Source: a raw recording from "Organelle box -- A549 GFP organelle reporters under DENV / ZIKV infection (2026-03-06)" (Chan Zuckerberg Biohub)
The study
Live A549 human lung adenocarcinoma cells, each well carrying one GFP-tagged organelle marker, were imaged in 3D every 6 h on a spinning-disk confocal, either uninfected or after dengue or Zika virus was added.

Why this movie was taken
It is one of 9 dengue fields (well C4) with this marker; the collection also has 8 Zika fields and 17 uninfected fields for comparison. Nobody chose it for what it shows. Two grey panels show the same field. Left: GFP-tagged ATG101, a marker for autophagosome formation sites, as a maximum projection that may not span the cells' whole depth (gamma 0.7, fixed contrast; the brightest parts can saturate). Right: label-free phase, one plane. Scale 0.353 µm per pixel. Only 4 frames, at 0, 6, 12 and 18 h after the first; filming began a few hours after virus was added, dose not given. No channel reports which cells are infected. Cells can move, divide or detach unseen between frames. Bleaching, drift and focus are uncorrected. Fields of one well may overlap and are not independent replicates.

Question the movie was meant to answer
Do the ATG101 signal and the cells' number, shape or appearance change over 18 h in a dengue-exposed well, and if so, how?

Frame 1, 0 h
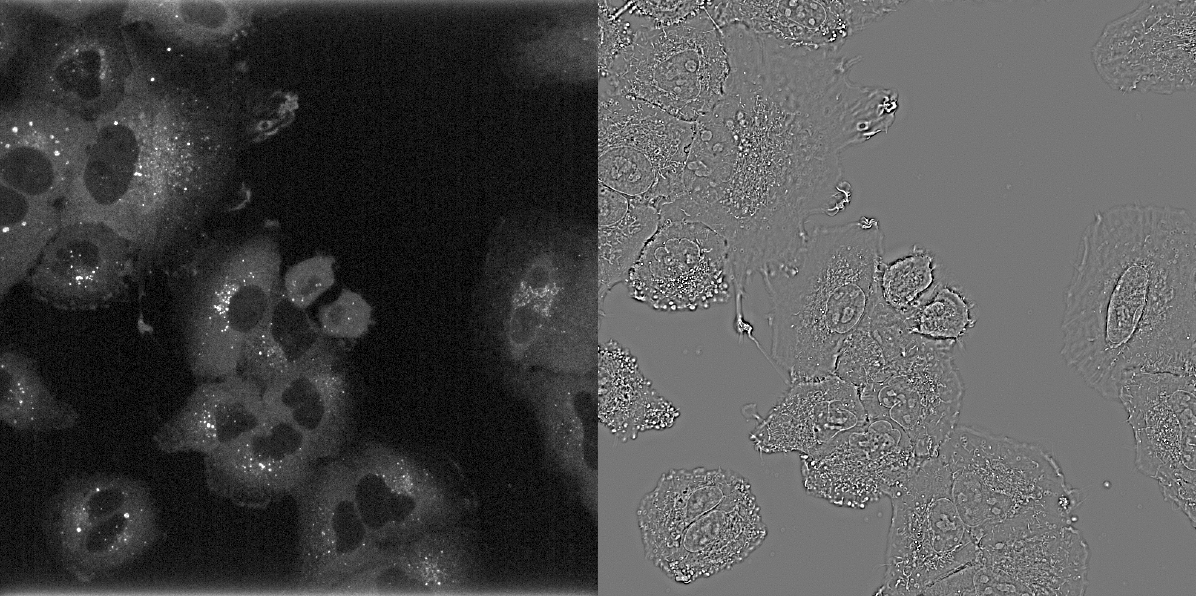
These A549 lung carcinoma cells carry GFP-tagged ATG101, which partners with ATG13 in the ULK1 kinase complex that starts autophagosomes. In other cells most of the complex stays diffuse in the cytosol, then gathers briefly at ER-associated sites when starvation or stress activates ULK1. Dengue virus replicates on remodelled ER, and other work links it to altered autophagy and lipid use, so the experiment asks whether ATG101 redistributes and whether the cells survive and divide as infection may proceed.

At this first time point, a few hours after virus was added, the cells hold both pools: diffuse ATG101 fills the cytoplasm and is largely excluded from the nuclei, while bright puncta collect beside many nuclei or scatter through the thicker cytoplasm of one broad cell. Puncta number differs greatly between neighbours. Some may be initiation sites, but the larger, brightest ones could be aggregates or lysosomal material, and one snapshot cannot measure autophagic flux.

The cells look healthy, mostly flat and adherent in loose islands with open substrate between them. Ragged, ATG101-containing remnants and a thin tether near the broad cell suggest edge retraction. Two small, compact neighbours are probably recent daughters. Nothing here identifies infected cells, and this is not a pre-virus baseline.

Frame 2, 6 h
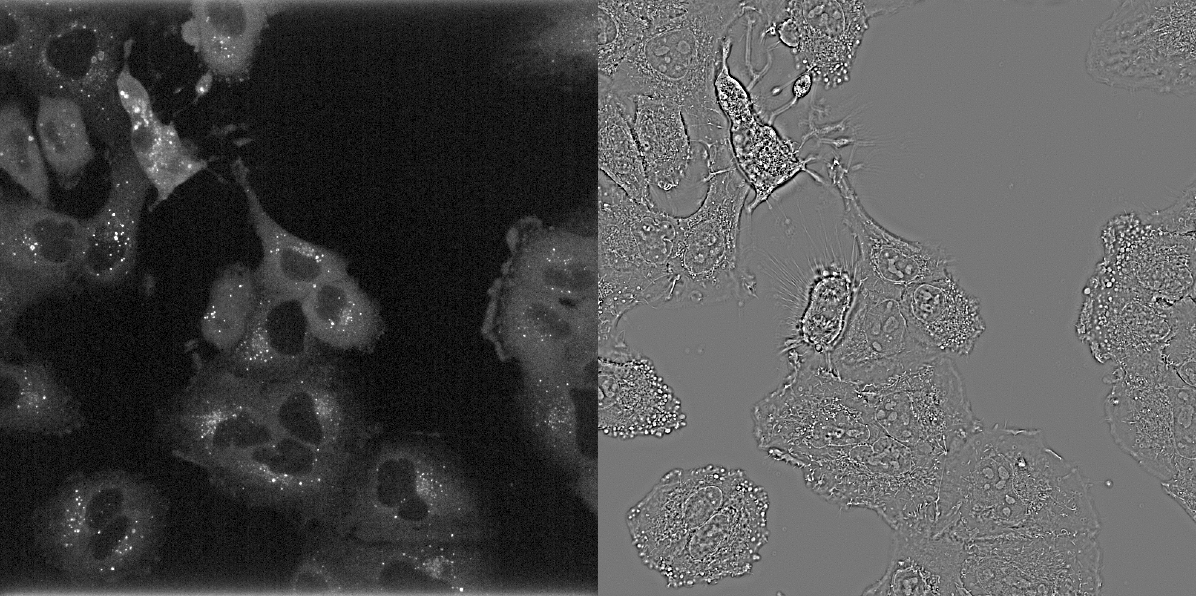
The cells are remodelling their attachments individually, with no shared ATG101 response and no net gain of substrate. The broad cell no longer occupies its area; a narrow, contracted cell with tethers lies at its former margin and is probably the same cell, though 6 h gaps prevent certain tracking. Its ATG101 signal is bright and coarse, but thickening alone concentrates diffuse protein, so this need not mean more autophagy.

Next to the compact pair, a cell has rounded up on radiating retraction fibres. The fibres spread over ground held at 0 h by a flat, puncta-rich cell, so it is very probably that cell. Its ATG101 now fills the whole body with no dark nucleus, and only about a third of its puncta remain. Mitosis fits this best, because fibres mark the old footprint and nuclear envelope breakdown would let cytosolic protein mix; thickness could hide a nucleus, so loss of adhesion is not excluded.

The two compact neighbours have apparently spread, one sending out a long process, and now show clearer nuclei and more juxtanuclear puncta, supporting the idea that they were recent daughters. Another smooth, puncta-poor pair at the left may be newly divided.

The isolated island with two nuclei stays spread while its few large puncta give way to many smaller ones, consistent with more ATG101 assembly sites. Infection could contribute, but nothing here separates it from ordinary stress or turnover.

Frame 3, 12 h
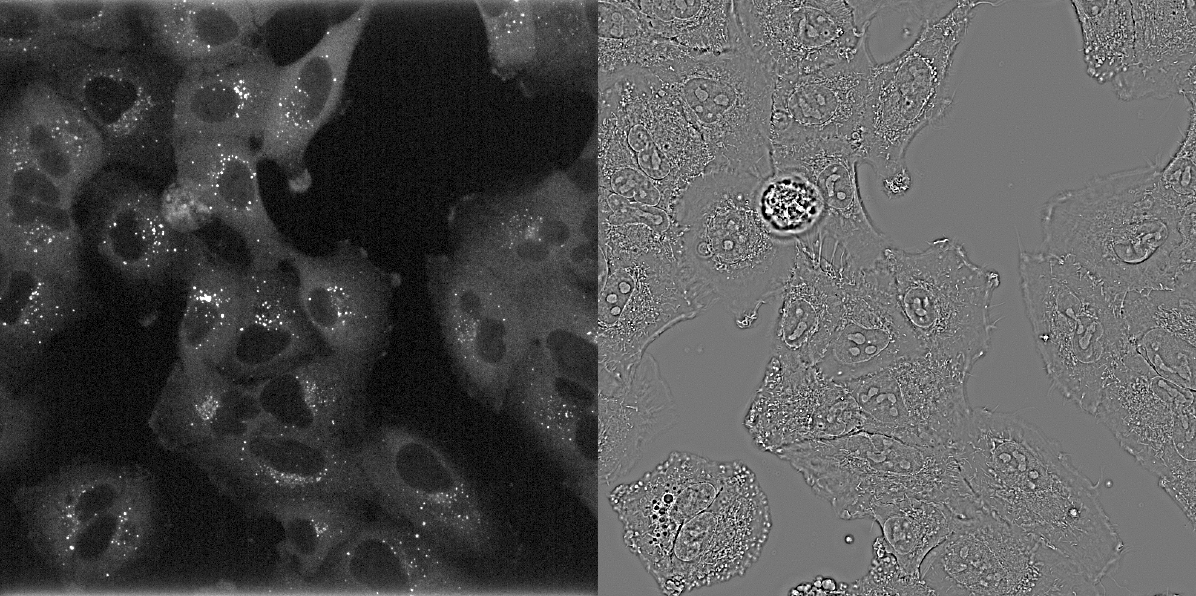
The cells have mostly spread and closed ranks, raising their cover of the substrate from about 61% to 76%. They refill the gap that the broad cell's contraction had opened, so the left and central islands are joined. More nuclei occupy this bridge, through division, migration or both, and a spindle-shaped cell with a blunt tail is newly present at its upper edge. Where the rounded cell with retraction fibres stood, flat cells now lie, which fits completed mitosis or re-spreading better than detachment; the division went unseen and no daughter pair can be picked out there.

One cell at the new junction is round, about 20 µm across and coarsely granular, with mottled ATG101 and no clear nucleus. It is probably dying, and could be the contracted cell from 6 h, now missing from its place. Its neighbours remain flat.

Many cells in the bridge hold bright ATG101 puncta beside or around the nucleus, while diffuse cytosolic protein persists. This suggests more assembly sites or slower clearance, but different cells now occupy the area. The isolated island's puncta have not kept multiplying. The boundary between its two nuclei, traceable since the start, now runs on into the cytoplasm, so these are probably two adjoining cells, and one has gained a cluster of a dozen or more round vacuole- or droplet-like bodies, the largest over 2 µm. Infection could contribute, but nothing here shows it.

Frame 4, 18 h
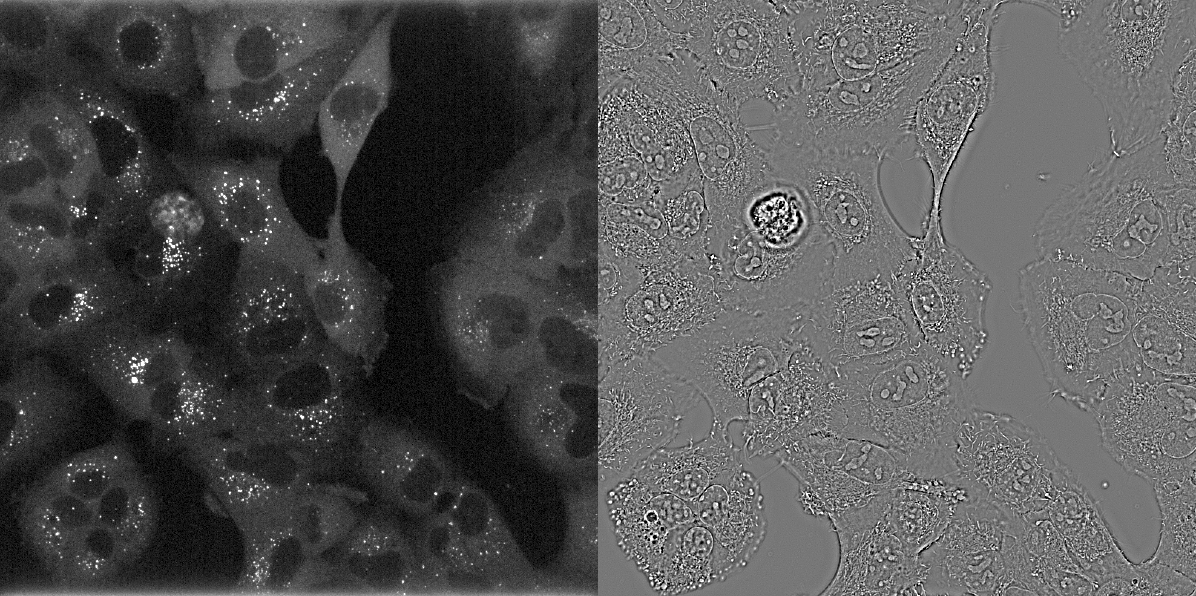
The cells keep growing and fill more open substrate, now covering about 86% of it, while ATG101 puncta increase in some cells rather than uniformly. The isolated pair now has four nuclear profiles, consistent with both cells having divided unseen, and its bright puncta have nearly doubled, so any pause in assembly around division is already over. Its vacuole-like bodies are fewer, by about half, but the largest persists with a few small ones. They did not prevent this apparent division, but they have not cleared. The spindle-shaped cell has replaced its blunt tip with a thin process reaching its neighbour, probably adhering there and enclosing a gap.

The rounded, granular cell persists with mottled ATG101, supporting death rather than mitosis, which usually finishes sooner. The flat cell beside it, probably the same neighbour as at 12 h, has roughly half again as many puncta, now packed tightly on one side of its nucleus. The cell on the dying cell's other side gains puncta to a similar degree, but so does the isolated pair, which touches no dying cell. Raised autophagy initiation, slower disassembly or aggregation could explain the increase; a response to the dying cell is only a guess that this comparison weakens.

The spindle cell and many right-hand cells remain mainly diffuse. Over 18 h, the population expands with little visible death; nothing here reports whether the puncta-rich cells are infected.

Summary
ATG101 works with ATG13 in the ULK1 complex, which is known to gather from the cytosol at ER-associated sites to start autophagosomes. In these A549 cells most ATG101 stays cytosolic throughout, with puncta mainly beside nuclei and in numbers that vary greatly between neighbours. At 0 h the cells form loose islands, with one compact pair that is probably newly divided. By 6 h the broad upper cell has apparently contracted, and a flat, puncta-rich cell has rounded on retraction fibres, probably in mitosis, with far fewer puncta; the compact pair has spread and gained puncta. By 12 h the gap left by contraction is closed, flat cells occupy the rounded cell's site, and a round, granular, probably dying cell lies at the junction. By 18 h cells cover about 86% of the substrate, against 61% at 0 and 6 h, the isolated pair shows four nuclear profiles, and several central cells carry dense juxtanuclear puncta. Division and migration probably both drive the filling. ATG13 stays at a forming autophagosome for only about 3 min in other work (PMC7138195), so true initiation sites seen 6 h apart are different sites. Puncta report where ATG101 assembles or accumulates, not how much autophagy is completed.

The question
Both ATG101 and the cells change, but the comparison gives little sign that dengue is the cause. Bright ATG101 puncta rise from about 119 to 176 per 10,000 µm² of cell area over 18 h, nearly all of the late rise in left and central cells, while the spindle cell and many right-hand cells stay mainly diffuse. Three uninfected fields rise too (113 to 139, 137 to 156 and 109 to 145), and two other dengue fields from the same well hardly change (142 to 152 and 137 to 142). This field therefore ends highest of the six, but the rise is not shared across its well. Replacement of cells and thickness could contribute. Nuclei rise from roughly 25 to 35 by eye, and most cells remain flat and adherent. The uninfected fields fill their substrate similarly (61 to 83%, 61 to 86% and 73 to 95%), so spreading and growth look ordinary here. Contraction and rounding at 6 h, and one probable death at 12 and 18 h, are individual events. No channel shows which cells are infected, six fields are few, and fields of one well are not independent, so a small or late dengue effect cannot be excluded.

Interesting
First, the cell beside the probably dying one gains and packs juxtanuclear puncta between 12 and 18 h. It could be responding to, or clearing, its neighbour, but the isolated pair, without such contact, gains at least as strongly. Confidence is very low. Caspase and LC3 reporters, filmed every few minutes, with puncta counted against distance from dying cells, would test this.

Second, the flat cell that rounds up by 6 h keeps only about a third of its puncta, and the compact pair gains puncta while spreading. Live imaging of ATG13 and WIPI2 puncta elsewhere found autophagy initiation repressed in mitosis and restored afterwards (PMC7138195), although another study found that CDK1 phosphorylation of ULK1 and ATG13 promotes mitotic autophagy, while seeing both proteins diffuse in mitotic cells (PMC7282624). The isolated pair is already puncta-rich within 6 h of its probable division, so any pause is short. Confidence is low to moderate, since rounding also hides puncta. A cell-cycle reporter and lineage tracking would test it.

Third, one cell of the isolated pair gains a cluster of vacuole- or droplet-like bodies at 12 h; about half remain at 18 h, including the largest, when four nuclei are seen. Dengue-induced autophagy can deplete lipid droplets in other cells (PMC3185800), but the nature of these bodies is unknown and one cell cannot show a viral effect. Lipid and lysosome dyes, with viral-protein staining, would distinguish them.

